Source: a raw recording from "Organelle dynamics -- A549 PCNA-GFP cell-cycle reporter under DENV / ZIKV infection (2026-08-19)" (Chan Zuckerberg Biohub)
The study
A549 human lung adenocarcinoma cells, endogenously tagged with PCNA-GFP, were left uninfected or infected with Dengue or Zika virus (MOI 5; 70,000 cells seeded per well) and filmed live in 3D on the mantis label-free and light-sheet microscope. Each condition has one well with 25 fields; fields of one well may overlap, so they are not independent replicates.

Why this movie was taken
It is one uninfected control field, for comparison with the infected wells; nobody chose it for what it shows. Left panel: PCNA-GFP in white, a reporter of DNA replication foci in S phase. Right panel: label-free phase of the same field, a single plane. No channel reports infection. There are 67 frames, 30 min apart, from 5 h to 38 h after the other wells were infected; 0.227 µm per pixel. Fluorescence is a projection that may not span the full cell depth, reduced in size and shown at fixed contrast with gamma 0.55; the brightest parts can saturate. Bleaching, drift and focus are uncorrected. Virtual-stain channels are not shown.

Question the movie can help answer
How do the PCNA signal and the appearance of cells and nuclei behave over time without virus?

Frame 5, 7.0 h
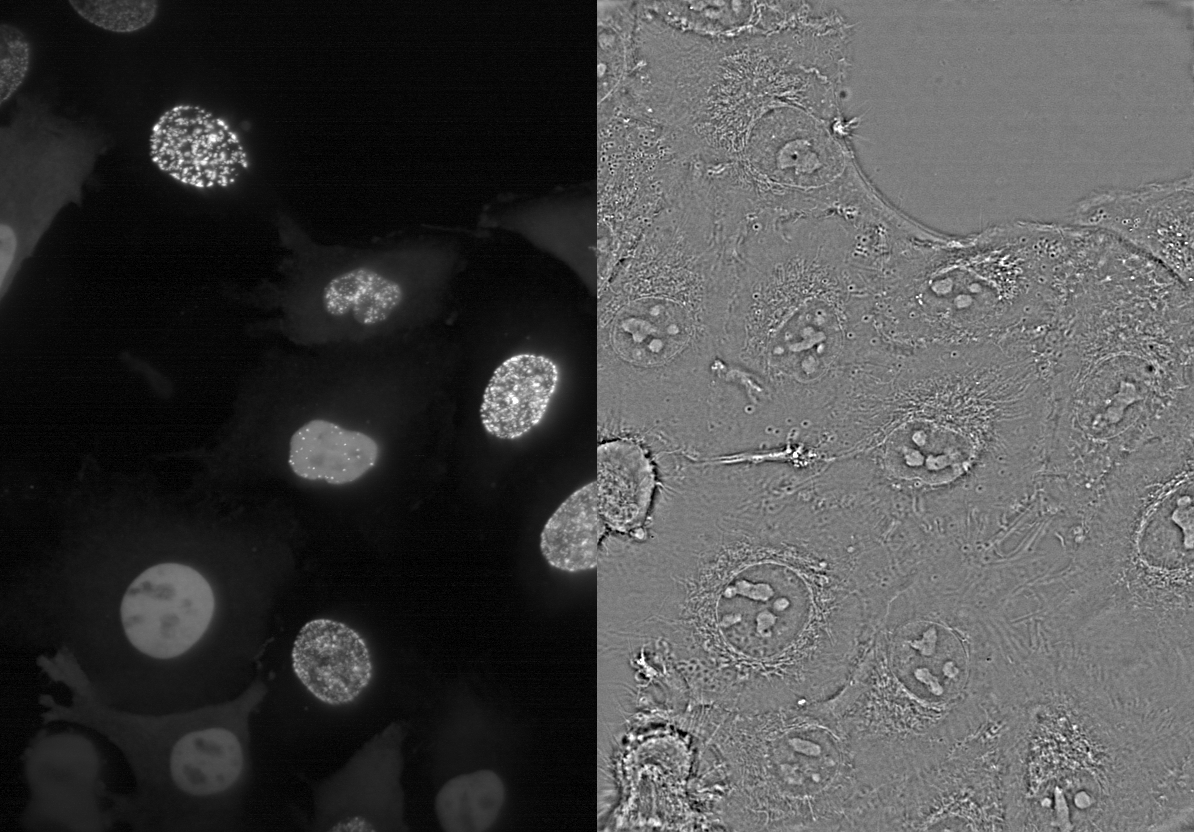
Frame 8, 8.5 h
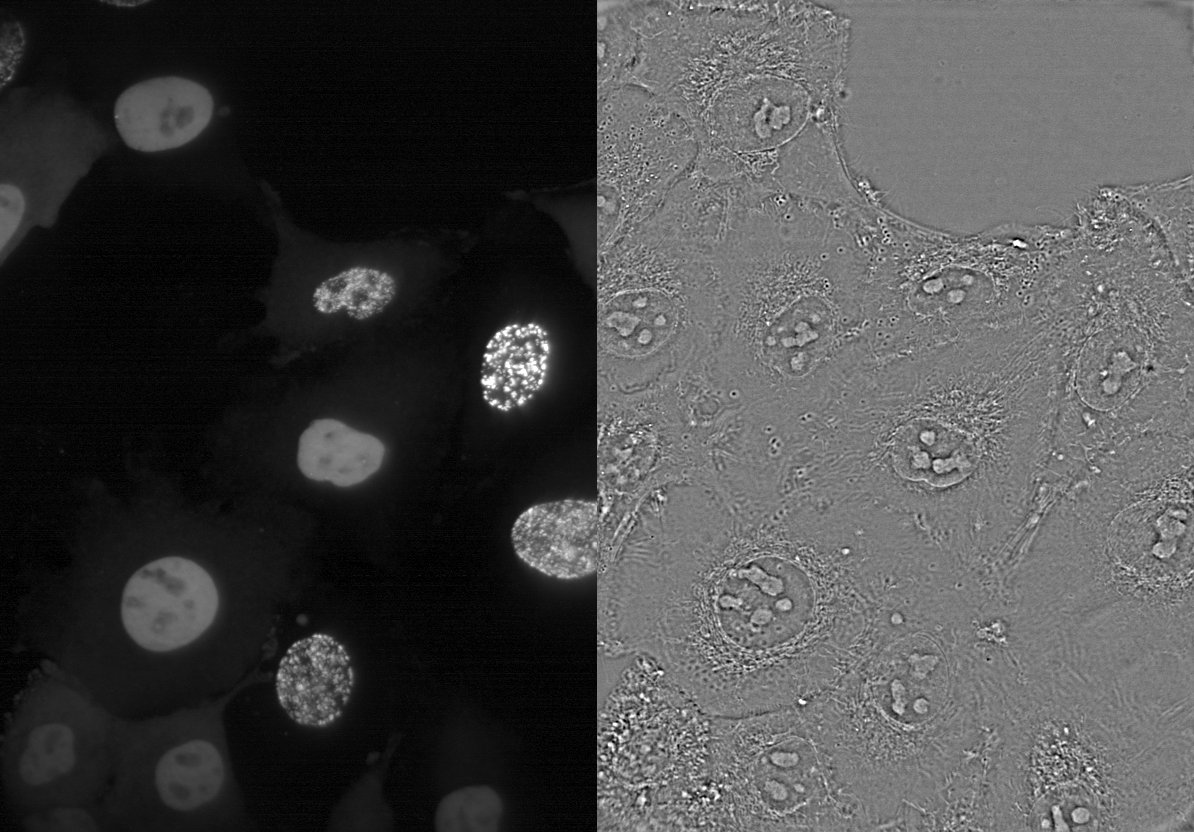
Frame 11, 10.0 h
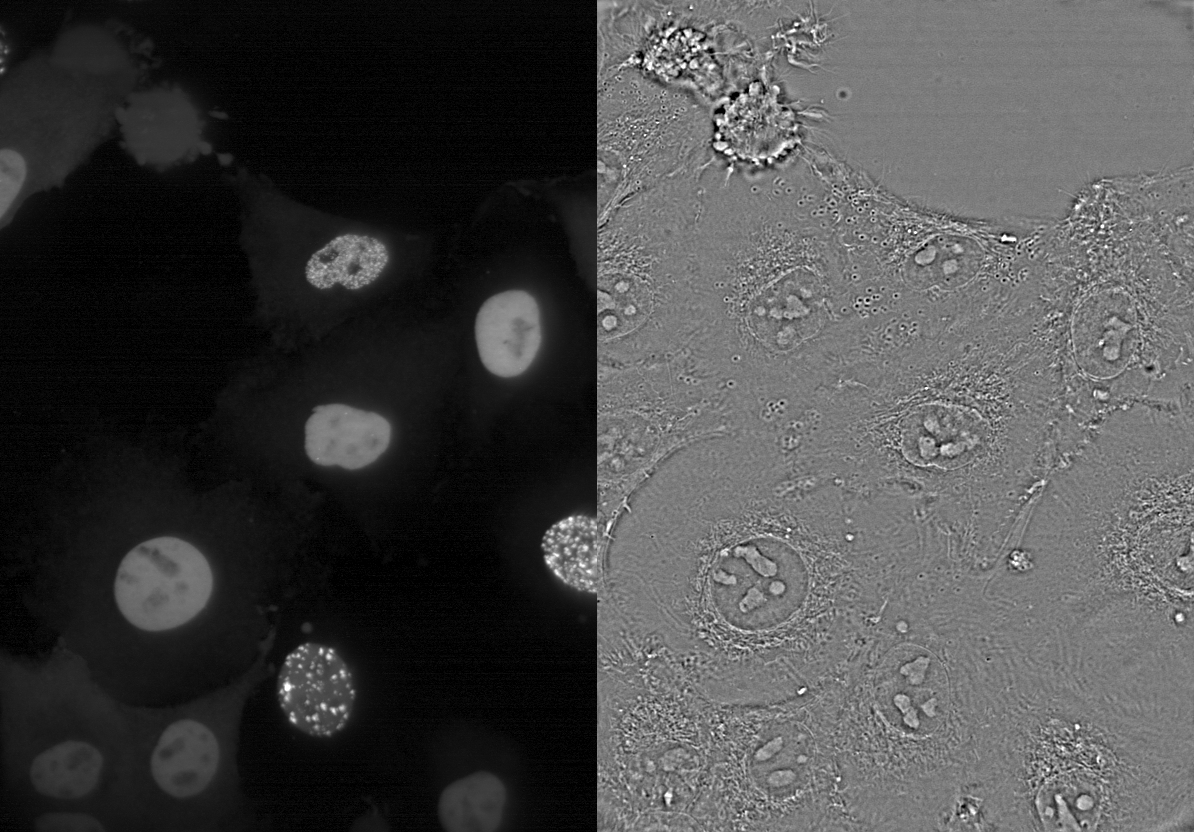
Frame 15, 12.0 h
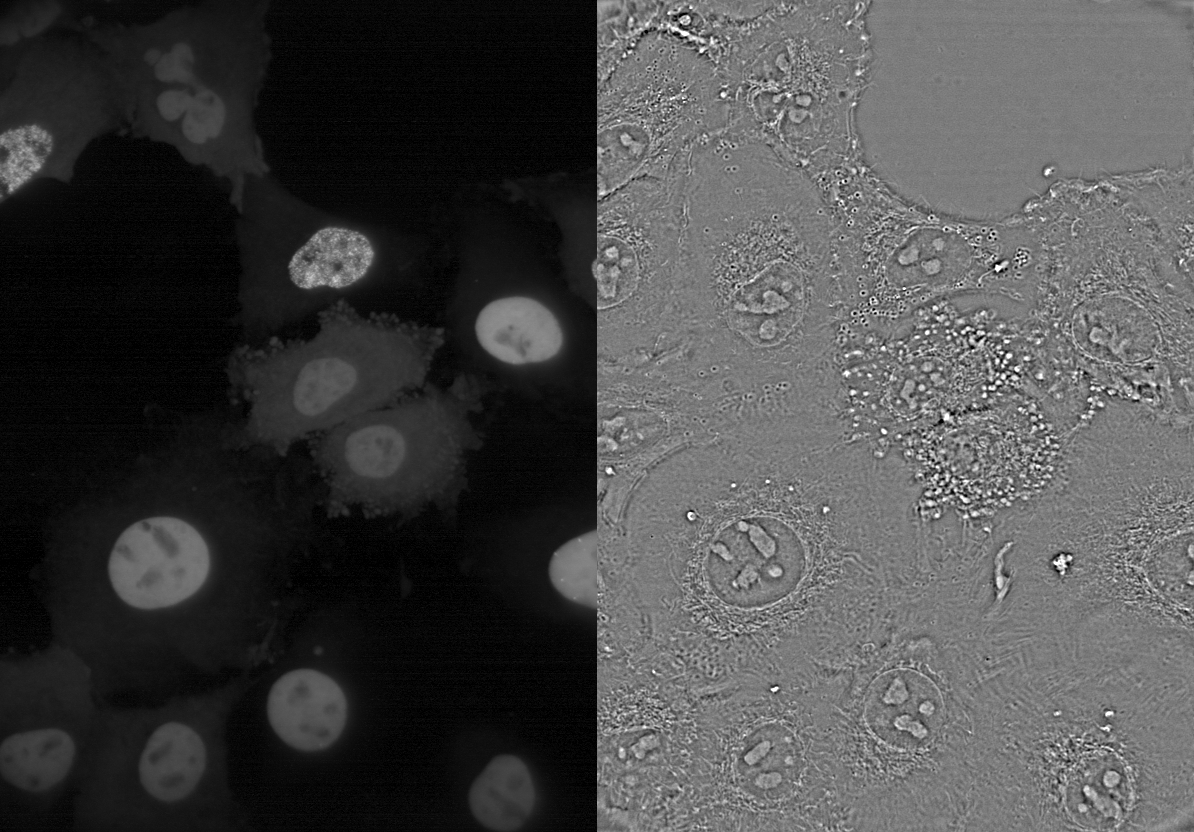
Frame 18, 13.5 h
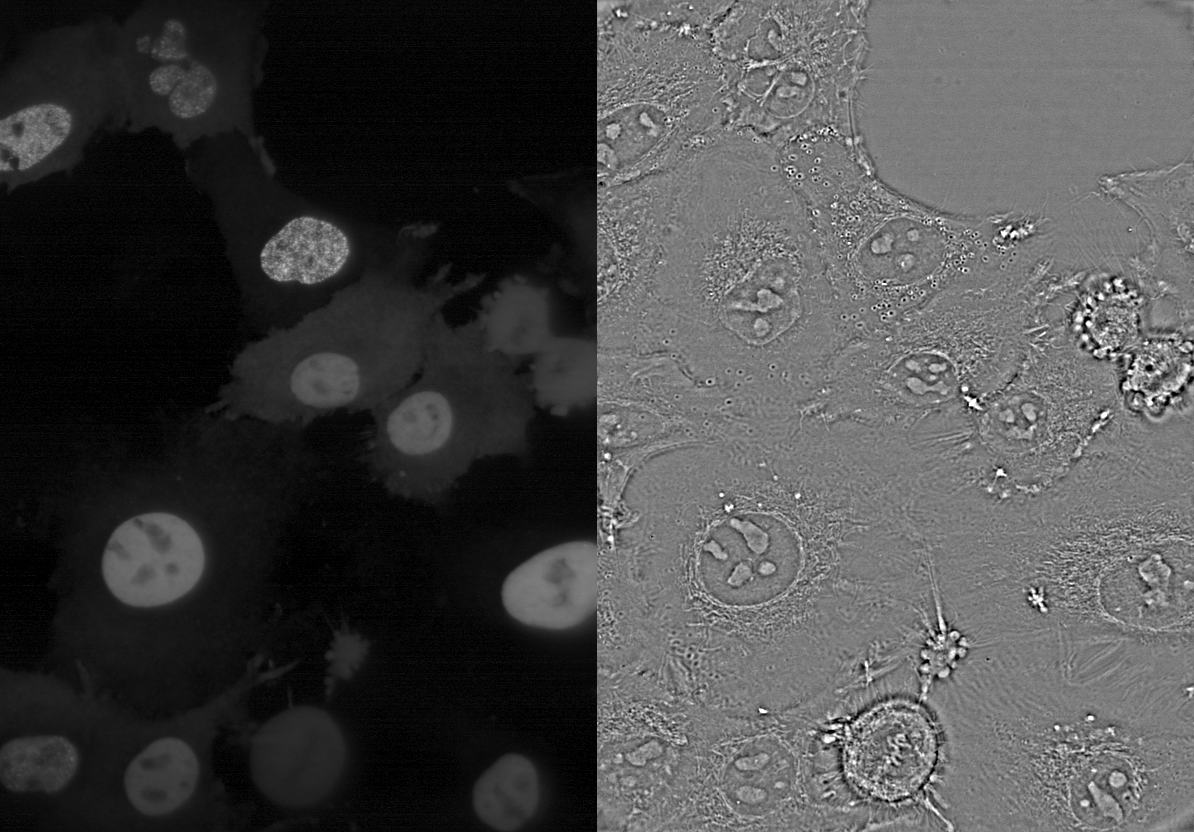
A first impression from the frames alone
The shortest G2 is followed by two malformed daughter nuclei, one of which has the shortest G1. Seen: this cell loses its coarse late-S foci by 8.0 h, with a few rim puncta still present, and has rounded by 9.5 h. Its G2 of about 1 to 1.5 h compares with 3 to 6 h in the other timed cells. Both daughters re-form lobed nuclei, one with several lobes and a small micronucleus-like body. The multilobed daughter shows foci at 13.5 h, after a G1 of only about 3.5 h. Inference: the mother may have entered mitosis before replication or decatenation was complete, missegregated chromosomes, and passed on high CDK activity that also shortened G1. This links three outliers in one lineage, but it is a single lineage and may be coincidence.

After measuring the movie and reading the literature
Quick division, lumpy daughter nuclei: probably coincidence
One uninfected lung-cancer cell divided unusually soon after copying its DNA and made misshapen daughter nuclei, one of which began copying DNA again early, but across about 30 other divisions in the same well these three things did not clearly go together, so the combination is probably chance.

What is missing first: no DNA label, CDK reporter or perturbation exists here, so cause is untested, and the association tests below came out non-significant.

Seen, in one lineage: the cell beside the open substrate has dense late-S PCNA foci until 7.5 h, is diffuse with a few rim puncta at 8.0 h and has rounded without a nucleus by 9.5 h, a G2 of 1.5 +/- 0.5 h. One daughter re-forms several lobes plus a small satellite that later carries replication foci; the other is irregular or bilobed for two frames and leaves the field. The lobed daughter shows foci at 13.0-13.5 h, a G1 of 3.0-3.5 h, the shortest of 24 mitoses whose daughters could be followed that long.

The link is not supported. Among 34 completed G2s in five uninfected fields of one well (1.5-6.5 h, median 3.5 h), the target ties with one cell in field 0007. That cell's daughters had only mild indentation, and the first began S 12 h after division. It is one comparator, and its mother was already lobed. Of 30 scorable mitoses 15 had some abnormal daughter; of 5 strongly lobed cases 3 followed G2s of 3.0-4.5 h. G2 did not significantly predict abnormality (rho -0.28, p 0.13), or daughter G1 in 13 lineages (rho -0.08) or with 12 censored mitoses added (log-rank p 0.18-0.84). The lobed daughter's next S (16.5 h) and G2 (5 h) are ordinary.

Against this reading: the shape trend runs in the proposed direction with and without the target, its bootstrap interval (-0.60 to +0.07) allows a moderate effect, the target is extreme on both durations, and both 1.5 h mothers had some daughter abnormality. I therefore put coincidence at about 0.75.

Could processing produce it? The abrupt loss of foci is not saturation (1.7% of pixels at frame 6, none after), and rounding is seen independently in phase. The projection may hide foci outside its depth, so G2 could be still shorter, and it can make a folded nucleus look like separate lobes; phase shows outlines of several lobes, but full stacks were not available. Thirty-minute sampling makes 1.5 and 2.0 h hard to distinguish. The fields share one well, and scoring was semi-blind.

The record reports none of this. The nearest opened paper, PMC6423720, found mother G2 and daughter G1 uncoupled in three other human lines; what is left is one coincident lineage in A549.

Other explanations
1) Premature mitosis with unfinished replication or decatenation causes missegregation (about 0.12; untested). For: rim puncta at frames 7-8, nucleus gone by frame 10; strands between lobes; negative trend. Against: residual puncta after S exit also last for hours in at least 4 cells with long G2 (other3 tracks 3, 7; other4 tracks 4, 9); strong lobing also followed G2 of 3.0, 3.5 and 4.5 h (3 of the 5 strongly lobed cases); no mitotic delay seen at 30 min sampling. 2) Inherited high CDK activity shortens G2 and next G1 (about 0.05; untested, no reporter). For: both short in this lineage; cyclin D overexpression couples them (PMC6423720). Against: first daughter S at 12 h after the other 1.5 h G2 and at 13 h after a 2.0 h G2; daughter A's own G2 is 5 h. 3) Pre-existing defect in the mother (about 0.05). For: dim body beside her nucleus before mitosis; the other 1.5 h mother in field 0007 was herself strongly lobed, which also makes her an imperfect comparator. Against: the target mother's nucleus was smooth and the body sits at the cell edge, bright in phase, like a bleb or debris. 4) Projection or sampling (about 0.03 for the whole pattern): see full report.

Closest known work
Nearest: PMC6423720 (opened, passages read): PCNA-mCherry time-lapse in RPE, U2OS and H9 cells; G1 and G2 highly variable; no coupling between mother G2 and daughter G1; cyclin D overexpression can couple G1 and G2. Same readout and question; differs in cell line, and the passages read do not score daughter nuclear shape. Left as new: only one A549 lineage in which a short G2, lobed daughters and a short G1 coincide. PMC12008674 (opened, passages read): shortening G2 with WEE1 inhibition gives mitotic delay; induced, not spontaneous. PMC11876327 (opened, passages read): A549 with tagged PCNA and CDK2 reporter; replication stress gives p21-dependent G1 arrest, opposite to a short G1. PMC6039720 (abstract only): blocking replication lets cells enter mitosis prematurely. PMC5364389 (abstract only): mother S-phase damage, p21 and daughter G1 arrest. PMC10941482 (abstract only): forced mitotic entry with intact Golgi gives multipolar spindles and binucleation.

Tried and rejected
Automatic solidity of daughter nuclei was discarded: thresholds leaked into cytoplasm or split lobes, and it gave the obviously multilobed target 0.92. A shuffled unlabelled sheet was scored by eye instead: one observer, semi-blind because I had seen the strips; 4 of 34 unscorable. An automatic S onset of 5.0 h for a daughter of the other 1.5 h mother was false (dim nucleus in bright cytoplasm); frames and trace put it at frame 31, 12.0 h. I first entered 12.5 h; correcting it leaves rho unchanged. Automatic S hits before division in field 0135 were neighbours. Residual puncta counts lay near the detector's background and did not separate the target from others. Censored daughters were taken one per mitosis from automatic tracks and not each checked by eye.

